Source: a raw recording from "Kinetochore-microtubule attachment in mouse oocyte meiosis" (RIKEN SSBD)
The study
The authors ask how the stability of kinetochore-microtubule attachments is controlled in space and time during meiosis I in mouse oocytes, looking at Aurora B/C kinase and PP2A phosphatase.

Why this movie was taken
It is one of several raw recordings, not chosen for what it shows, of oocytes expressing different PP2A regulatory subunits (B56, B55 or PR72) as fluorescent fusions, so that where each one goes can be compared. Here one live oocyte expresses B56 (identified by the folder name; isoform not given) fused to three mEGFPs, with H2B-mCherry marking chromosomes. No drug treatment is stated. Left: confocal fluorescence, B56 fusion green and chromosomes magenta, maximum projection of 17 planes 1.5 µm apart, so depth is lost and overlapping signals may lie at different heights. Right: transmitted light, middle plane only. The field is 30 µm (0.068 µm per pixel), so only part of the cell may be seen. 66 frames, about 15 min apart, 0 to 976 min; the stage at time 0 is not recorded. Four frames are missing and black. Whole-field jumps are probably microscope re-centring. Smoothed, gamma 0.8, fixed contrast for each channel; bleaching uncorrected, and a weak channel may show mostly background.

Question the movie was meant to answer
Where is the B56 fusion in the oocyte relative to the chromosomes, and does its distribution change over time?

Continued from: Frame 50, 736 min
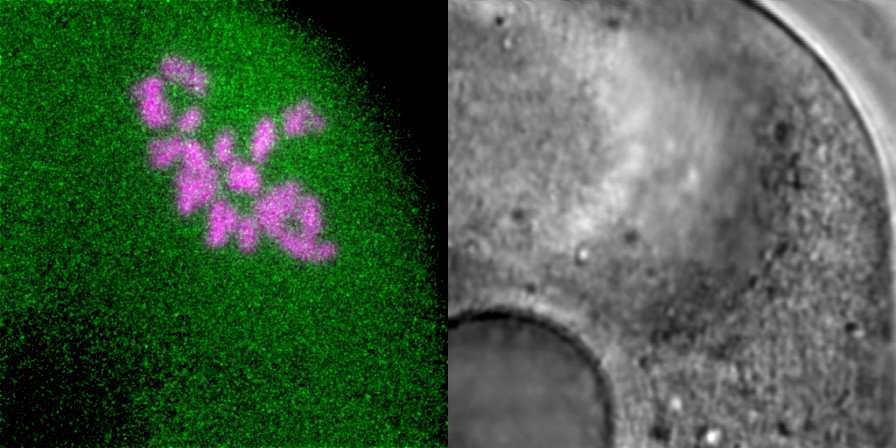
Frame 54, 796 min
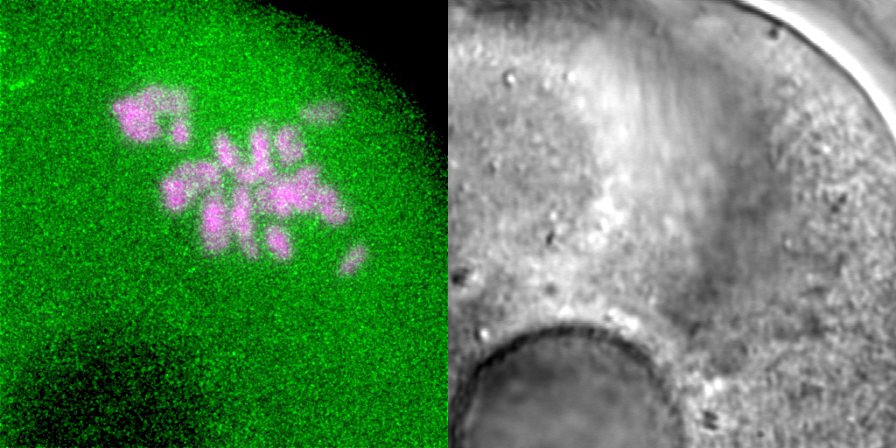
The oocyte still does not settle its dyads onto a metaphase II plate; the belt is loosening again. At 751 min one dyad lies about 4 µm poleward of the belt end; by 766 min none stands so far out, but at 796 min a similar body is out on the same side, possibly the same dyad. Others project toward the opposite pole. The rods remain roughly parallel to the spindle streaks, so the spindle is probably bipolar and some attachments remain unstable. No two sets segregate, which argues against anaphase II.

The cluster forming the belt's upper end also breaks away between 766 and 796 min, leaving a gap. This reopens the question from 736 min: it could be dyads leaving the plate or separate polar body chromosomes.

B56-3mEGFP brightens diffusely by 796 min, without paired chromosomal foci. A thin streak about 9 µm beyond the detached cluster persists from 766 min; it may be the presumed midbody patch returning to view, but its identity is uncertain.

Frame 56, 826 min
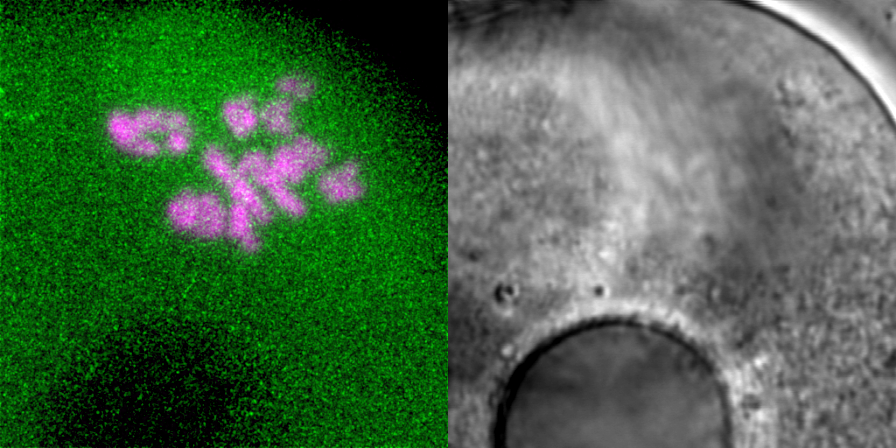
The oocyte's metaphase II spindle is probably turning while the dyads it holds stay unaligned. Between 796 and 826 min the rods in the middle of the group and the streaks through the granule-poor zone tilt in the same direction, as if chromosomes and microtubules rotate together. The small poleward outlier stays about 2 µm clear at 811 min. The body standing at that end at 826 min, beside the belt, is about three times larger in area and H2B signal, so it is probably a dyad leaving the end of the belt, with the small outlier lying over it, not the outlier returning alone. Two other bodies open a gap of about 2 µm on the side facing the oocyte edge, and dyads at one end merge into a compact mass, perhaps by overlap. Unstable attachments could produce this looser arrangement, but tilt could too. No two sets segregate.

The detached cluster keeps its shape and barely turns with the rest, which favours separate polar body chromosomes over dyads on this spindle.

B56-3mEGFP dims diffusely by 826 min, without paired chromosomal foci. The thin streak does not fade with it: at 811 min it is an open arc, and at 826 min part of the arc remains at the field edge. A structure that keeps its brightness as the cytoplasm dims fits a midbody remnant better than fluctuating cytoplasm.

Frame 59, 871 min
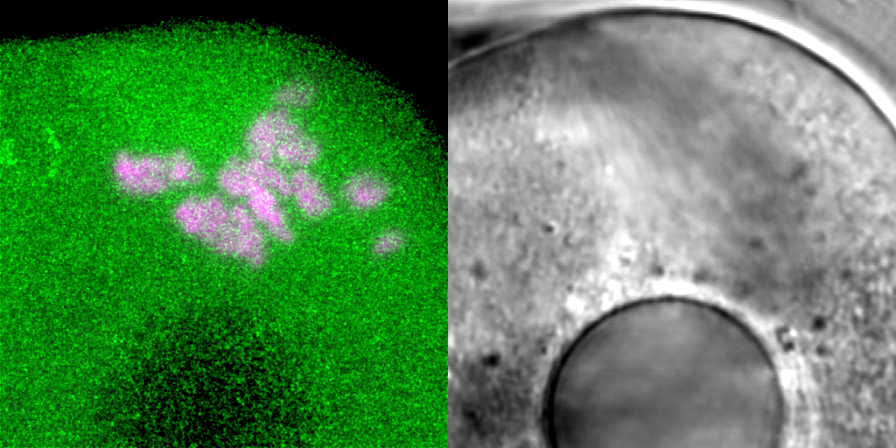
The oocyte still does not hold its dyads on a metaphase II plate, and two chromosome bodies now stand off one end of it. At 841 min they lie together, about 2 µm clear of the belt, the smaller one looking like a tail. By 856 min they are apart, and at 871 min their centres are 3-4 µm from each other. The smaller body matches the outlier last seen alone at 811 min in size and H2B signal, and the two together account for the joined body, so this is probably two overlapping bodies moving apart, not one dyad splitting. The smaller holds about a third of the larger one's H2B signal, so it could be a small dyad or a single chromatid. The central rods stay parallel to the spindle streaks, so unstable attachments are more likely than tilt alone. No two sets segregate.

B56-3mEGFP brightens diffusely at 856 and 871 min, including over chromosomes, without paired foci. It also marks a ring about 3 µm wide beyond the detached cluster, clearest at 856 min and broken by 871 min. The earlier streak was probably one side of this ring, which fits a midbody remnant seen end-on, though a vesicle is possible.

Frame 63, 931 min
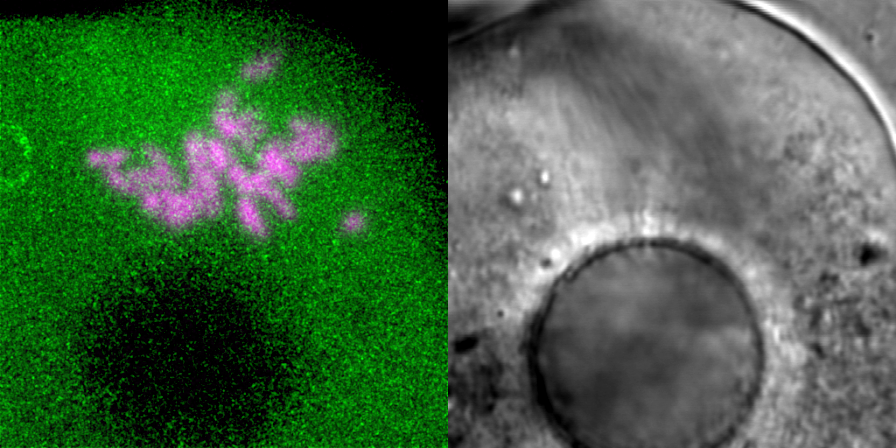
The oocyte still exchanges dyads between its loose metaphase II belt and positions off it, without starting anaphase II. The larger outlier stays near the belt at 886 and 901 min and has rejoined it by 931 min, while its smaller companion remains about 3 µm clear. Their different fates fit two independently moving bodies. Meanwhile a faint body on the side facing the oocyte edge leaves the group by 886 min, stands about 3.5 µm away at 901 min, and is back to within about 1.5 µm at 931 min. This body and the small companion are alike in size and H2B signal, each well below a typical dyad, and they lie on opposite sides of the belt. They might be sister chromatids that parted early, or simply two small or partly out-of-focus dyads. Streaks still cross the granule-poor zone, so a spindle persists and continued attachment turnover is likely, although tilt may contribute.

The previously detached cluster merges with the lower dyads by 886 min and stays with them, which weakens my assignment of it to the polar body, though projection overlap remains possible.

B56-3mEGFP stays diffuse, without paired chromosomal foci. Its ring persists at the field edge, hollow at 901 and 931 min; a midbody remnant or vesicle still fits.

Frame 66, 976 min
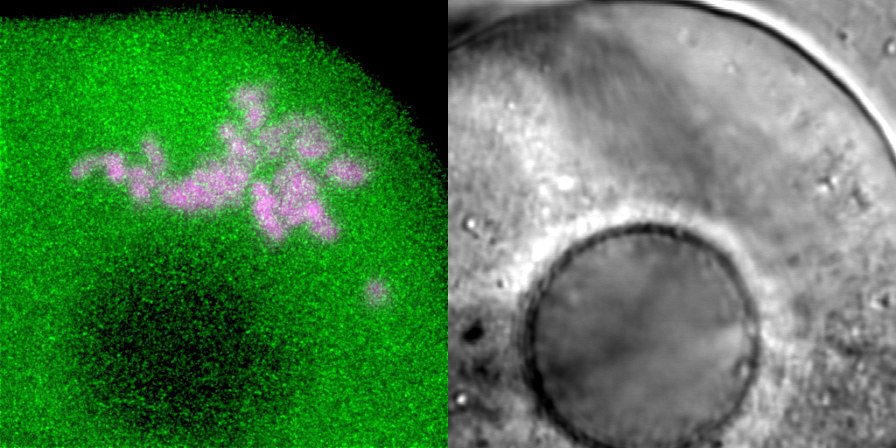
The oocyte ends the recording still in an unsettled meiosis II, exchanging dyads on and off its belt without starting anaphase II. The outlier facing the oocyte edge moves back toward the group by 946 min and can no longer be told apart from it by 976 min. Meanwhile, the small body on the other side stays isolated, with a gap to its nearest neighbour that varies between about 3 and 4 µm without a steady trend. It may be a poorly attached dyad or a single chromatid. The belt grows from about 17 to 20 µm long, and one end becomes a loose chain. Spindle streaks persist, so continued attachment turnover is likely, with tilt contributing.

B56-3mEGFP brightens diffusely at 976 min, including between chromosomes. Its ring probably left the field. Across the movie, the fusion enters the former nuclear area after envelope breakdown and remains mostly diffuse, without convincing kinetochore or centromere foci; its one lasting concentration is the patch and ring that follow anaphase I, probably the midbody and its remnant. A weak bound pool could be hidden by cytoplasmic signal, so this does not exclude recruitment. Whether the fusion affects alignment cannot be judged without a control.

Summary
Cdk1 activation normally drives an oocyte out of prophase arrest. Microtubules then spread and align bivalents while Aurora B/C and PP2A tune their attachments. Here the nuclear envelope broke down between 15 and 30 min, chromosomes condensed, and bivalents spread to about 23 µm by 90 min, probably on a growing microtubule ball. They gathered into a belt by 180 min. Bivalents stretched along the presumed spindle axis, made poleward excursions and returned, as expected of attachment turnover. Homologues probably began to separate between 360 and 375 min and were about 20 µm apart by 390 min; no tight plate was recorded beforehand.

The retained chromosomes stayed condensed, with no interphase nucleus, and spread again by 465-496 min. They formed a belt by 571 min, but it repeatedly loosened, reformed and shed outliers until 976 min, without anaphase II. Spindle rotation explains part of this. The chromosome cluster at one belt end, and hence whether polar body chromosomes overlap the retained set, remains unresolved.

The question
The movie answers this partly. B56-3mEGFP is mainly cytoplasmic and weaker over the intact nucleus at 0 min. After envelope breakdown it fills the former nuclear area by 45 min. It then stays diffuse around and between chromosomes, with no reproducible paired foci (255, 736 and 976 min); averaging isolated meiosis II chromosomes shows no gain at their ends, where added spots 15% above the local level would show. One clear change in distribution follows anaphase I: a faint patch between the separating sets at 390 min, then a bright compact patch from 465 min that settles at the presumed oocyte-polar body boundary. Overall brightness swings together with transmitted light, so most of it is imaging, and strong signal over chromosomes at 976 min, which rises with the cytoplasm, is not evidence of recruitment. Projection and cytoplasmic signal could hide a weak kinetochore or centromere pool.

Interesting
1. B56 probably collects at the midbody and its remnant (patch from 465 min, ring about 3 µm wide at 856-931 min). Two other B56 oocytes of this dataset form such a patch after anaphase I, while two B55 oocytes do not, which argues against autofluorescence; a third B56 oocyte showed none. In other cells B56 binds the midbody protein Cyk4 [PMC5586252], and in mouse oocytes its centralspindlin partner MKLP1 moves from midzone to midbody to the boundary with the polar body [PMC10654508]. Confidence is moderate to high for the patch, moderate for the ring. Co-image MKLP1 with wild-type and motif-binding-mutant B56.

2. Anaphase I began about 6 h after envelope breakdown from a loose belt. Another B56 oocyte also divided from a loose belt, and two B55 oocytes entered anaphase roughly an hour later in recording time. Excess B56 might stabilise attachments or silence the checkpoint early, but so few cells cannot show it. Confidence is low. Compare uninjected, mEGFP-only and PP2A-binding-mutant B56 oocytes, imaging Mad2 and securin.

3. Dyads stay unaligned for hours, and two small bodies of similar H2B content stand on opposite sides of the belt at 886-931 min, one still isolated at 976 min. Early sister separation or unstable attachment of small dyads could explain them. Confidence is high that they are isolated and low about the cause. Label centromeres to count them per body, and test cold-stable microtubules.

